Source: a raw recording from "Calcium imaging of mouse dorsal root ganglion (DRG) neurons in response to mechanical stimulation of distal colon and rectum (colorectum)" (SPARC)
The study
Mouse colorectum, spinal nerves and T12 to S1 DRGs are kept attached ex vivo in 32–34°C Krebs solution. The colorectum is distended, sheared by fluid flow, then perfused with chemicals. The collection was made to characterise responses of colorectal afferents to these stimuli and locate the neurons within ganglia.

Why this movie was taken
It is one of many recordings. An S1 DRG (female, 15.7 weeks, saline group) is filmed in widefield; the file name indicates mucosal shear (20–30 ml/min in the record). VGLUT2 neurons express GCaMP6f, brighter when calcium rises. Only a small share of a ganglion's neurons serve the colon. Top: fluorescence, reduced in size. Bottom: same field aligned, each spot's rise over baseline relative to its surroundings (black none, white 4%), lightly smoothed in space and time; it hides field-wide changes, and focus shifts, movement or debris can light it up; rings or crescents when tissue shifts are probably dust. 175 frames, 0–34.8 s, about 0.2 s apart; one in 12 of 2100 kept, so brief events may be missed. Stimulus onset and scale not recorded.

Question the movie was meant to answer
Does calcium change in any neurons of this ganglion during the recording, and if so where and when?

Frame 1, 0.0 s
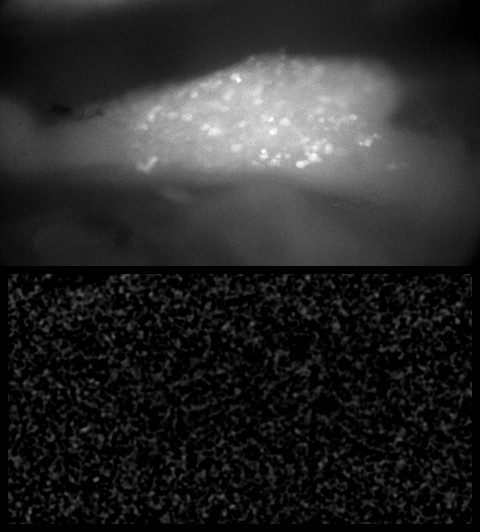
This S1 dorsal root ganglion houses the cell bodies of sensory neurons, each sending one axon branch to peripheral tissue and the other toward the spinal cord. A few of them innervate the colorectum, which is still attached through its nerves. When shear flow deforms the mucosa, mechanically gated channels in sensitive endings should depolarise them, or epithelial cells may release transmitter onto them. The resulting spikes travel to the ganglion and invade the soma, where voltage-gated calcium channels open. GCaMP6f in the VGLUT2 neurons, most of them glutamatergic afferents, reports that calcium entry. In other neurons it rises within tens to hundreds of milliseconds and decays over a fraction of a second or more, so a spike train should appear as a soma-sized brightening.

At this moment the ganglion shows no detectable local calcium response. Dozens of round somata stand out, clustered especially along one flank, above a diffuse glow probably from deeper, out-of-focus neurons and axons, and the ganglion tapers into nerve or root. Their unequal brightness probably reflects indicator level, depth or resting calcium, and does not by itself mean firing. The relative-change map holds only fine speckle, inside and outside the ganglion alike, so it is noise. Whether flow has begun is unknown.

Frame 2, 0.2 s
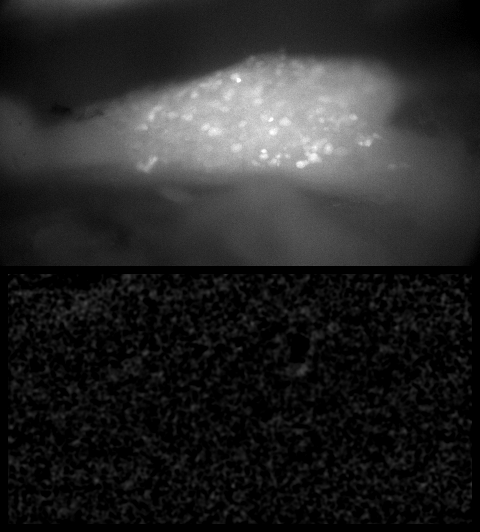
The ganglion's neurons remain without a detectable local calcium response over these first 0.2 s. The same somata keep their relative brightness, and none gains a compact, soma-sized rise on the relative-change map. The weaker speckle there probably reflects the temporal smoothing and says nothing about calcium.

The one faint structure, in the upper middle of the ganglion, pairs a dark patch larger than a typical soma with a dim brighter edge. A firing neuron should fill its own outline with signal, so this paired loss and gain fits a slight tissue shift or dust better than calcium entry.

The quiet could mean that flow has not started, that the few colonic afferents here are below threshold, or that isolated spikes admit too little calcium to stand out above the out-of-focus glow. This interval cannot separate those possibilities.

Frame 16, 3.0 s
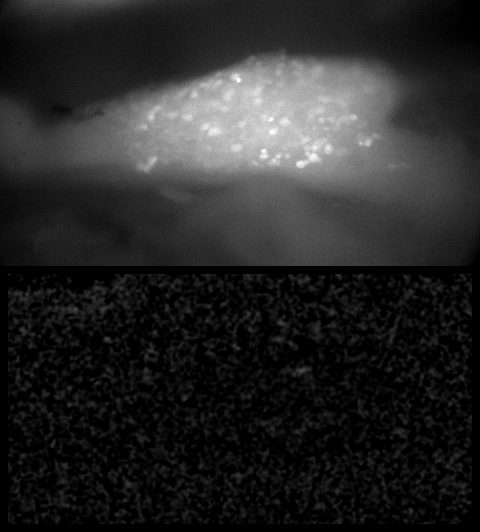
The ganglion's neurons still show no convincing local calcium response through 3.0 s. A soma driven by a sustained spike train should accumulate calcium and stay bright across several neighbouring frames, yet no soma-sized rise builds and holds on the relative-change map. This argues against newly started, strong firing in the well-focused VGLUT2 neurons. It leaves open isolated spikes, activity in deep cells, and tonic firing steady enough to be absorbed into the baseline.

The dark patch in the upper middle of the ganglion persists to about 2.0 s and has largely faded by 3.0 s, leaving a faint smudge near its lower edge. Its dim rim shifts from side to side while the centre stays dark, which supports the earlier reading of dust or slight tissue movement over calcium entry. The faint haze along the upper margin of the map lies outside the ganglion, so it does not report neuronal activity there.

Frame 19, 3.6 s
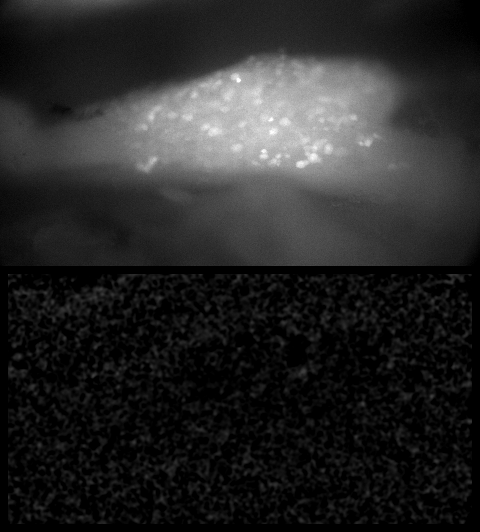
The ganglion's neurons show no detectable local calcium response between 3.0 and 3.6 s. The in-focus somata keep their relative brightness, and no soma-sized rise emerges from the speckle on the relative-change map. A half-second of quiet adds little to the earlier limits: weak or deep activity could still be hidden, and flow may not have begun.

The dark patch in the upper middle of the ganglion, which had nearly faded, re-forms by 3.4 to 3.6 s, while the faint smudge along its lower edge weakens. A neuron relaxing from earlier firing could darken relative to baseline, but it should do so within its own outline. This patch is larger than a typical soma and comes and goes with a shifting rim, so small back-and-forth tissue movement past dust remains more likely. Bath flow or pulling through the attached nerve could cause such movement, but neither is visible here.

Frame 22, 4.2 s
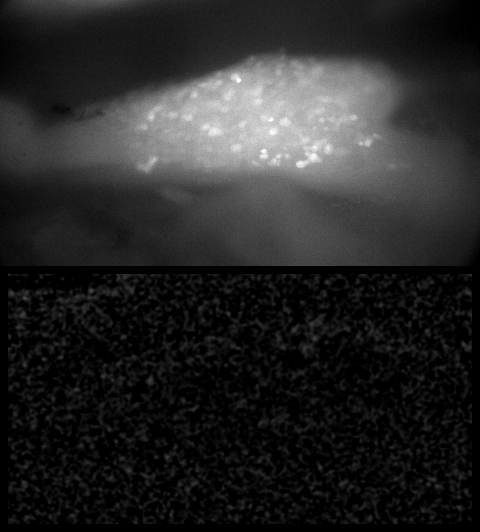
The ganglion's neurons remain without a detectable local calcium response through 4.2 s. The in-focus somata, including the crowded group along the lower flank, keep their relative brightness, and no compact rise builds within any soma's outline. The quiet still cannot tell us whether flow is absent or whether the few colonic afferents here are silent or too weakly driven to detect.

The dark patch in the upper middle of the ganglion shrinks again from 3.8 s and is nearly gone by 4.2 s. Meanwhile the faint signal at its lower edge fades and a patchy haze appears along its upper side. A loaded neuron would rise and decay in one place, so this swap of sides supports slight movement of the tissue or of dust over it. Weak calcium entry into deep, blurred neurons could also look hazy, but the haze is barely above the speckle and would have to persist while the patch stays still to suggest that.

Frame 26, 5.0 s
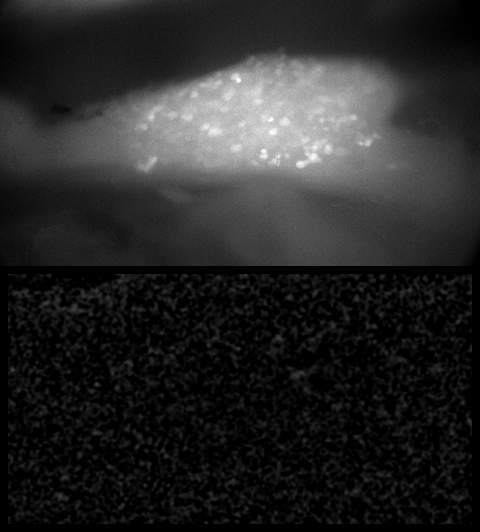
The ganglion's neurons still show no convincing local calcium response through 5.0 s. The closest candidate is a faint, roughly soma-sized rise among the bright somata near the tapered end, visible at 4.2 to 4.4 s and lost in the speckle by 4.8 s. A brief calcium transient could last that long. But at 4.4 s a thin line of signal, with a dark band beside it, also runs along the ganglion's upper edge there, so slight tissue movement could equally create a small rise beside bright somata. With so little amplitude and no repeat yet, I would not count it as firing.

In the upper middle of the ganglion, the haze above the dark patch does not persist: it weakens after 4.4 s, and a smudge returns along the lower side by 4.8 to 5.0 s. This makes weak calcium entry into deep neurons less likely there and favours back-and-forth movement.

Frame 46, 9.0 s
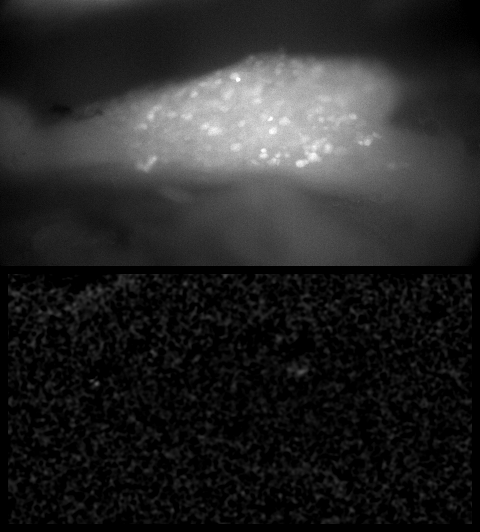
The ganglion moves abruptly between 8.6 and 8.8 s, by only a few percent of a soma's width, and stays displaced at 9.0 s. The nerve that joins it to the colorectum may have transmitted a pull as mucosal flow began; another shear recording of this ganglion shows a similar step. Bath or stage movement remains possible, because flow timing was not recorded. No well-focused soma yet fills with signal and holds it, so no neuron responds convincingly through 9.0 s.

The most persistent candidate lies along the lower edge of the dark patch in the upper middle of the ganglion, where a faint rise recurs from 5.6 s and is clearest at 7.0 and 9.0 s. It changes shape and stays paired with the dark patch, so movement or dust remains more likely than calcium entry into a blurred neuron.

Other brief signals also fit movement. A pinpoint, smaller than a soma, appears on the brightest soma near the upper edge at 7.0 s, and the sharp speck at 9.0 s, beside debris bordering the taper, accompanies the shift itself.

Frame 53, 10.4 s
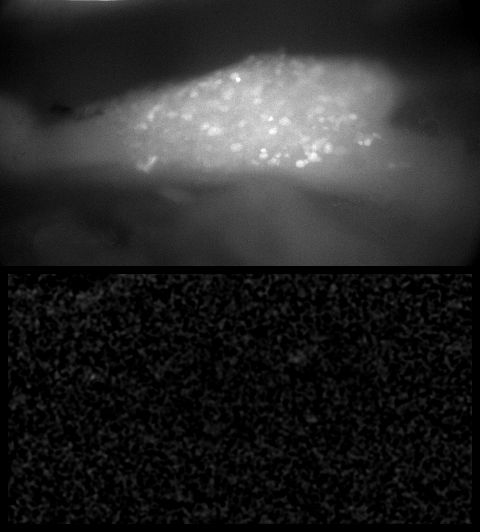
The ganglion's neurons still show no convincing local calcium response through 10.4 s. The in-focus somata keep their relative brightness, and none fills its outline with a sustained rise, so the limits on weak or deep firing are unchanged.

The faint rise in the upper middle of the ganglion holds from 9.0 to 9.6 s, flattening into a short streak. It is nearly gone by 10.0 to 10.2 s and returns weakly, slightly displaced, at 10.4 s. In a blurred neuron, a short burst of spikes could let in calcium that clears within about half a second, so the timing alone does not exclude firing. The changing shape and position fit poorly with a fixed soma, however, and still favour movement or dust.

The speck beside the debris at the taper fades by 9.4 s and faintly reappears at 10.4 s. With no soma there, this recurrence points to recurrent slight motion, which could also affect the central smudge.

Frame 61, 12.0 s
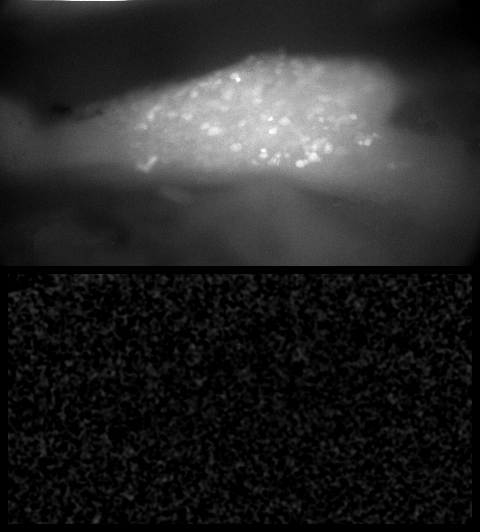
A neuron probably fires at 11.6 s, in the half of the ganglion nearer the taper, giving the first good candidate for a calcium response. Its signal jumps by nearly 3% within 0.2 s, is still high at 11.8 s and falls by more than half by 12.0 s. The rise is compact, about the width of a soma, and lies in a dim gap between well-focused somata that hold steady. A spike or short burst in a weakly labelled or slightly deep VGLUT2 neuron would give this fast rise and slower fall in place. A weaker rise at 10.6 to 10.8 s may be an earlier spike. The tissue does not move at 11.6 s, so a shift is a poor explanation, but one clear event still leaves drifting dust possible. A faint rise among the lower-flank somata at 10.4 to 10.6 s disappears by 11.0 s and does not count as firing.

The central smudge persists, changing shape, until 11.4 s, then vanishes by 11.8 s, as does the remnant of the speck beside the taper. That both are lost over the same interval, one of them where no soma is visible, weakly supports shared tissue motion over calcium entry there.

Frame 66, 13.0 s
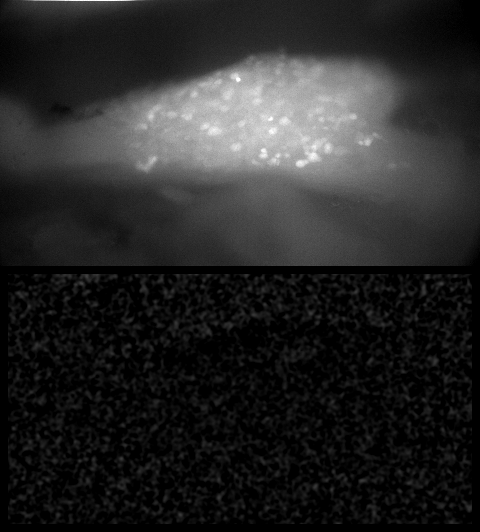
The neuron that probably fired at 11.6 s, in the half of the ganglion nearer the taper, clears its calcium and stays silent through 13.0 s. Its signal is small at 12.2 s and at the noise by 12.4 s, a decay in place over roughly half a second that fits GCaMP6f after one or a few spikes. The other somata in focus keep their relative brightness, so weak or deep firing elsewhere remains unresolved.

The faint rise in the upper middle of the ganglion, lost at 11.8 s, returns at 12.2 s and is clearest at 12.4 s. It weakens at 12.6 s, flattens into a slanted streak by 12.8 s and spreads into haze by 13.0 s. Repeated bursts in a blurred, deep neuron could recur like this, but that cell's glow should keep roughly the same shape each time. The changing outline, with a vague darker area appearing toward the upper edge by 13.0 s, again favours slight tissue movement or dust.

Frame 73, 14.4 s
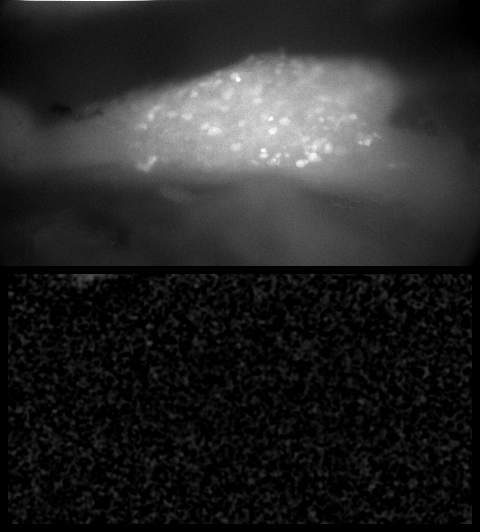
The ganglion's neurons show no convincing local calcium response between 13.0 and 14.4 s. The neuron that probably fired at 11.6 s stays at its baseline, so its firing is sparse, and none of the somata in focus fills its outline with a lasting rise.

In the upper middle of the ganglion, the faint rise gathers again into a compact smudge at 13.4 to 13.6 s, then is almost lost by 14.0 s. A burst in a deep, blurred neuron could come and go this quickly. But this is another weak return in a place where the shape keeps changing, so movement or dust remains the better explanation.

The clearest new signal, a haze building at 14.2 to 14.4 s, lies well outside the ganglion beside a very bright structure at the field's edge. With no labelled somata visible there, it probably reflects slight movement of that structure or a change in its scattered light, and it says nothing about colonic afferents.

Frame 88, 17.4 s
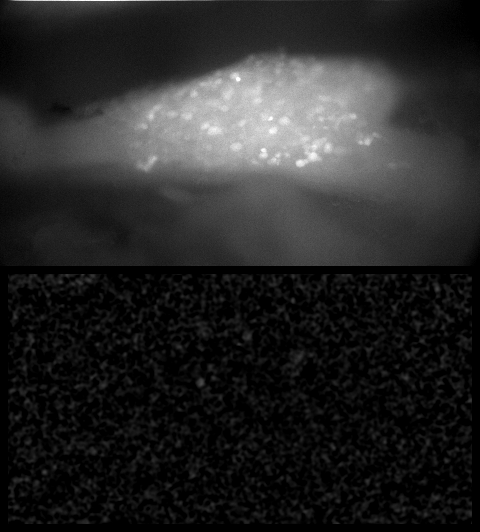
The neuron in the half of the ganglion nearer the taper fires again, at 16.6 s and once more at 17.4 s, in the same place as at 11.6 s. Each time its signal jumps by about 2.5% within 0.2 s, and after the first jump it has returned to baseline by 17.0 s. Between 13 and 16.4 s it was silent. Repeated sharp rises with slower decay, filling one soma-sized area while neighbouring somata hold steady, fit separate spikes or short bursts opening the soma's calcium channels. The ganglion does not shift with either rise, so dust or motion is now a much weaker explanation. The cell has no clear resting outline, probably because it is weakly labelled or slightly deep.

A spot at 15.2 to 15.4 s beside a bright soma nearby is clearly displaced from this neuron and gone by 16.0 s, so it belongs to something else. The smudge and dark patch in the upper middle return weakly, still fitting movement or dust. Elsewhere the focused somata keep their relative brightness, so the response is very sparse.

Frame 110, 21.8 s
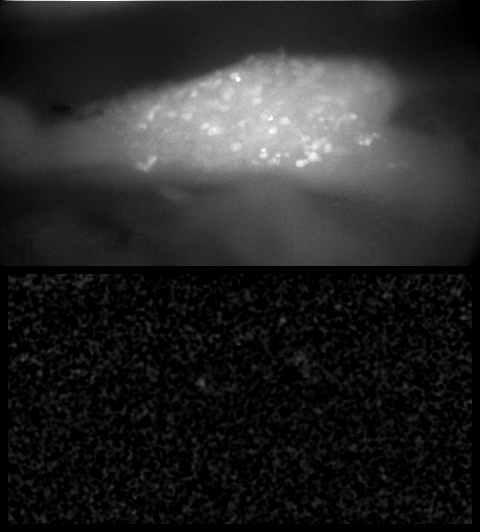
The neuron in the half of the ganglion nearer the taper keeps firing in single, separated events. Its calcium is cleared within about half a second of the 17.4 s rise, reaching baseline by 18.0 s, then jumps again at 18.8, 20.6 and 21.8 s. Intervals of roughly one to two seconds leave time for most of the calcium to be removed between events, which suits a slow train of one or a few spikes. In colorectal afferents recorded with this indicator, single spikes usually exceed 3% and clear in one to two seconds (PMC6513768); out-of-focus light could shrink them here.

A faint ring at 20.8 to 21.0 s lies beside this neuron, offset by about a soma's width, so it is probably dust and does not argue against firing in the cell. The upper-middle smudge and dark patch also wax and wane. A weak rise recurs near the brightest soma by the upper edge, clearest at 17.8 and from 19.6 to 21.0 s. It has no sharp, well-separated transients and lies near edges that drift, so movement is likely there, although a weak deep neuron is possible.

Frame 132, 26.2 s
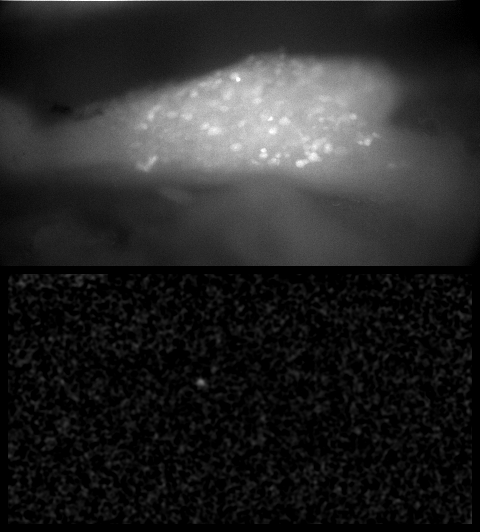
The neuron in the half of the ganglion nearer the taper now fires faster, and the case for true calcium responses is strong. After the 21.8 s event it returns to baseline by 23.0 s, then jumps at 23.2 s, 24.0 s and 25.4 s, and from 26.0 s it holds near 3%. Spikes that arrive before the last calcium is cleared would add up in this way, whereas a slow tissue oscillation would not give abrupt rises with slower falls. Each rise fills the same soma-sized area, neighbouring somata hold steady, and tissue displacement explains little of the signal.

Its rising rate could reflect growing mechanical drive on its ending or sensitisation of the ending; neither is visible here. The upper-middle smudge is present at 24.8 s, when the neuron is quiet, and is lost by 26.2 s, when it is bright, so the two do not share one cause. The other focused somata show no sustained response.

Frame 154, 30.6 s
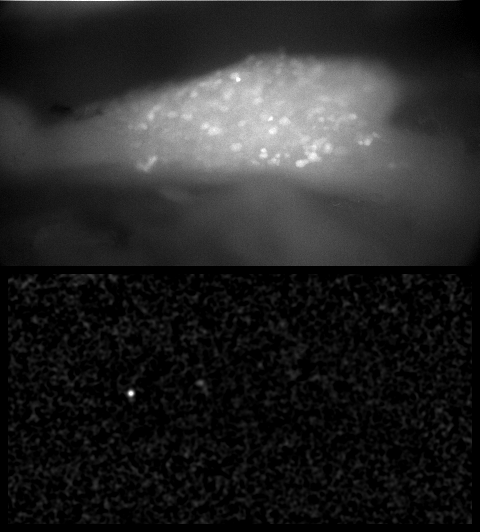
Two neurons are active in this interval. The one in the half of the ganglion nearer the taper fires its fastest so far: its calcium stays mostly raised from 26.2 s, with fresh jumps near 27.8, 28.8, 29.6 and 30.2 s, the last reaching nearly 4%. Spikes about a second or less apart would stack calcium like this before pumps can clear it.

A second neuron, near the tapered end, responds abruptly between 30.0 and 30.2 s. Its rise of about 12% is the largest so far, compact and about the size of a small soma, and a spot emerges in the fluorescence just beyond a brighter soma on the taper side. By 30.6 s it has already lost over a third of that height. A spike or short burst invading the soma and opening its calcium channels would produce this fast, filled rise. Tissue shift should also disturb the neighbouring somata, which stay steady; a drifting fluorescent particle remains possible until the signal fully decays in place.

The two cells behave differently, one in a train and one in a single event, so they need not share a cause. Whether mucosal shear drove either is unknown without stimulus timing.

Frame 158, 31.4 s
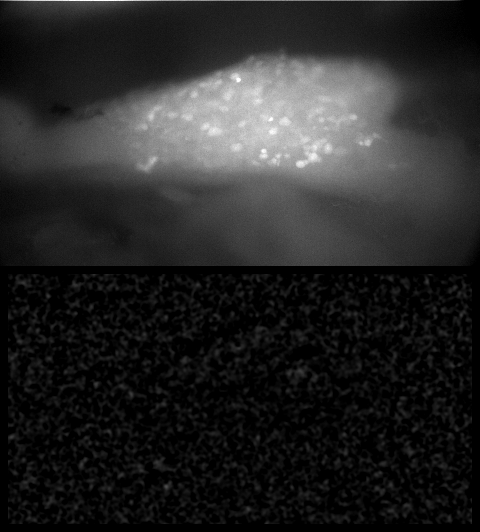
Both active neurons are clearing calcium. The neuron near the tapered end falls from about 7% at 30.6 s to near noise by 31.4 s, in place and without a ring or paired dark patch, so a drifting particle is now less likely. A decay constant of about 0.7 s fits what GCaMP6f shows after one or a few spikes. Calcium channels probably closed as firing stopped, while pumps and buffers lowered free calcium and the indicator released its own.

The neuron in the half nearer the taper also falls back to baseline by about 31.2 s and stays there, ending its train. At nearly the same time, between 30.6 and 30.8 s, the ganglion moves abruptly back toward the position it left at 8.8 s. This neuron's whole train lies within that 22-second displacement. If the two shifts mark flow starting and stopping, the cell fired only during flow, as a mucosal or stretch-sensitive colorectal afferent would. The shift is too small to create the earlier jumps, but the link to flow remains an inference.

The upper-middle smudge faintly returns, without evidence of firing there.

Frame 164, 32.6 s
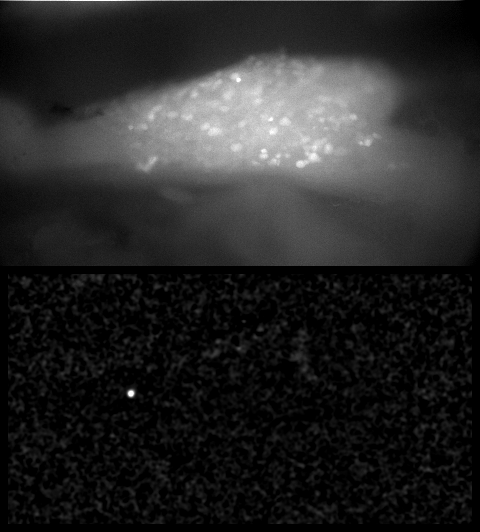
The neuron near the tapered end of the ganglion fires again, about 2.4 seconds after its first response. It is close to baseline through 32.4 s, then jumps by about 16% within 0.2 s, and at 32.6 s forms a filled, compact spot at the top of the map's range. A distinct spot returns in the fluorescence just beyond the same brighter soma, which holds steady. Rise, decay in place and a second rise fit spikes reopening the soma's calcium channels after its calcium had cleared, and make a drifting particle or tissue shift much less likely.

The steep climb suggests a new spike or short burst, but GCaMP6f and the sampling hide the number of spikes. This event comes after the ganglion moved back at 30.8 s; if that shift marks the end of flow, ongoing shear did not drive it, and spontaneous firing becomes more likely.

The neuron in the half nearer the taper has not resumed clear firing, so the two cells are not responding together. The upper-middle smudge stretches into a faint, shape-changing streak, still fitting movement. No other focused soma responds.

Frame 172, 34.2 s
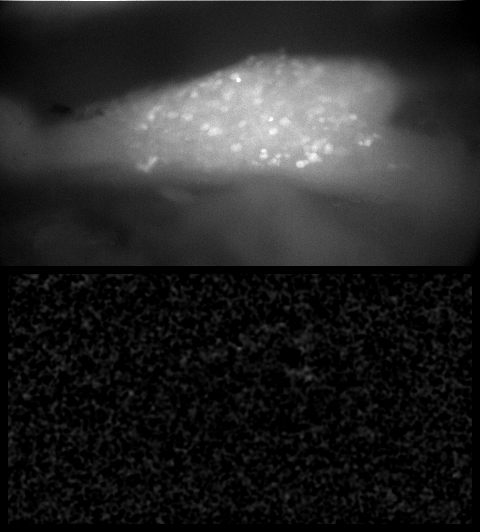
The neuron near the tapered end is clearing the calcium from its second response. Its signal stays at the top of the map's range through 32.8 s, then falls in place, quickly to 33.4 s and more slowly until it is barely above the speckle at 34.0 to 34.2 s. The matching spot in the fluorescence is gone, while the brighter soma next to it holds steady. Two cycles of rise and smooth decay at one fixed site are best explained by spike-driven calcium entry followed by pumping and buffering.

This transient is stronger than the first and stays visible somewhat longer. More spikes, or more closely spaced ones, could admit more calcium, but a higher peak decaying at the same rate would also take longer to reach the noise. The cell does not refire by 34.2 s, so it appears to fire in brief, separate events, whether driven or spontaneous.

The upper-middle dark patch returns with its lower smudge, again fitting movement or dust, and no other focused soma responds.

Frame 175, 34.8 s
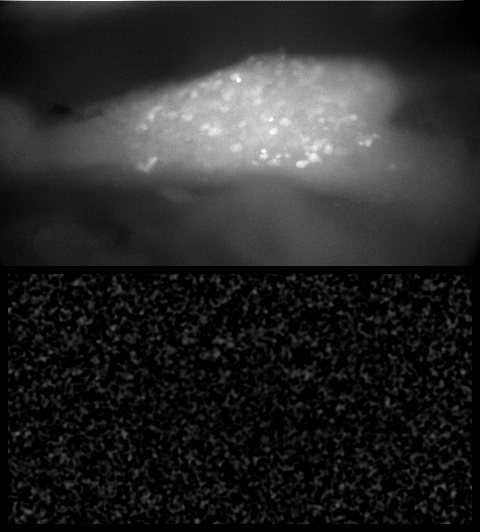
The neuron near the tapered end finishes clearing calcium from its second response and does not fire convincingly again before the recording ends. A trace of signal remains in place at 34.4 s, is fainter at 34.6 s and is lost in the speckle at 34.8 s, where coarser noise, probably from less temporal smoothing at the end of the recording, could hide a weak remnant. The slow tail fits the last free calcium being pumped out or buffered while GCaMP6f releases its own.

The upper-middle dark patch and its lower smudge persist to 34.6 s and are unclear at 34.8 s, and a faint signal flickers near the brightest soma by the upper edge; both still fit movement or dust.

Over the whole movie, two neurons responded. One, in the half nearer the taper, fired about a dozen small transients from 11.6 to 30.2 s and was silent before and after. The other, at the tapered end, fired twice, at 30.2 and 32.6 s. The first train lies within the ganglion's displacement from 8.8 to 30.8 s, so flow probably drove it. The second neuron straddles the end of that period and fits spontaneous firing at least as well.

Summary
This S1 ganglion houses sensory somata, a few of which serve the still-attached colorectum. Spikes that reach a soma open voltage-gated calcium channels, and GCaMP6f in VGLUT2 neurons reports the calcium that enters. Two neurons responded while the other focused somata kept their relative brightness. Weak, deep, steady or very brief firing could have been missed.

The first neuron, in the half of the ganglion nearer the taper, was silent until at least 10.6 s. It then gave about a dozen small, abrupt transients of 2 to 4% from 11.6 to 30.2 s, closer together after 23 s, and was back at baseline by about 31.2 s. All of them fall between two small, abrupt shifts of the ganglion, at 8.8 and 30.8 s, which probably mark flow starting and stopping. The second neuron, near the tapered end, fired twice, at 30.2 s (about 12%) and 32.6 s (about 16%), and cleared its calcium with a decay constant of 0.55 to 0.7 s. The upper-middle smudge changed shape and stayed paired with a dark patch, so movement or dust explains it better.

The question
Largely answered. Calcium rose in two neurons. One lies between well-focused somata in the half nearer the taper and has little resting outline; its clear events begin near 11.6, 16.6, 17.4, 18.8, 20.6, 21.8, 23.2, 24.0 and 25.4 s, and it stays mostly raised from then to 30.6 s. The other lies at the tapered end, just beyond a brighter soma, with events at 30.2 and 32.6 s. In other recordings of this ganglion the first neuron also responds during distension and during a second shear test, and is quiet at their start and end, so it very probably serves the colorectum. The tapered-end neuron shows no response in either. A weak rise by the upper edge near the brightest soma, about 17 to 25 s, is unresolved. Flow timing is inferred from tissue movement, and ganglion-wide changes are not excluded.

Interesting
1. The first neuron responds to both shear and distension. An earlier study with this kind of preparation found mucosal and muscular afferents in S1 but no muscular-mucosal ones (PMC6513768). It could be a rare mixed afferent, or flow could stretch the wall enough to drive a muscular one. My confidence that it responds to both is good, but its class is uncertain. Recording luminal pressure during flow, then matching that pressure without flow, would separate these.

2. The first neuron fired slowly at first and faster late in the inferred flow period. Wall stretch may have built up, or the ending may have sensitised. In the second shear recording it was most active early instead, so this pattern is not fixed. Repeated, time-stamped flows with rests of different length would test both ideas.

3. The tapered-end neuron fired once just before the inferred end of flow and once after it. Spontaneous firing, or a response to some other change, fits better than steady shear drive, but two events are weak evidence. Longer no-flow recordings, then local anaesthetic on the colonic nerve, would tell firing that starts in the gut from firing that starts in the ganglion. Both active cells are hard to see at rest, so choosing cells by brightness would have missed them.

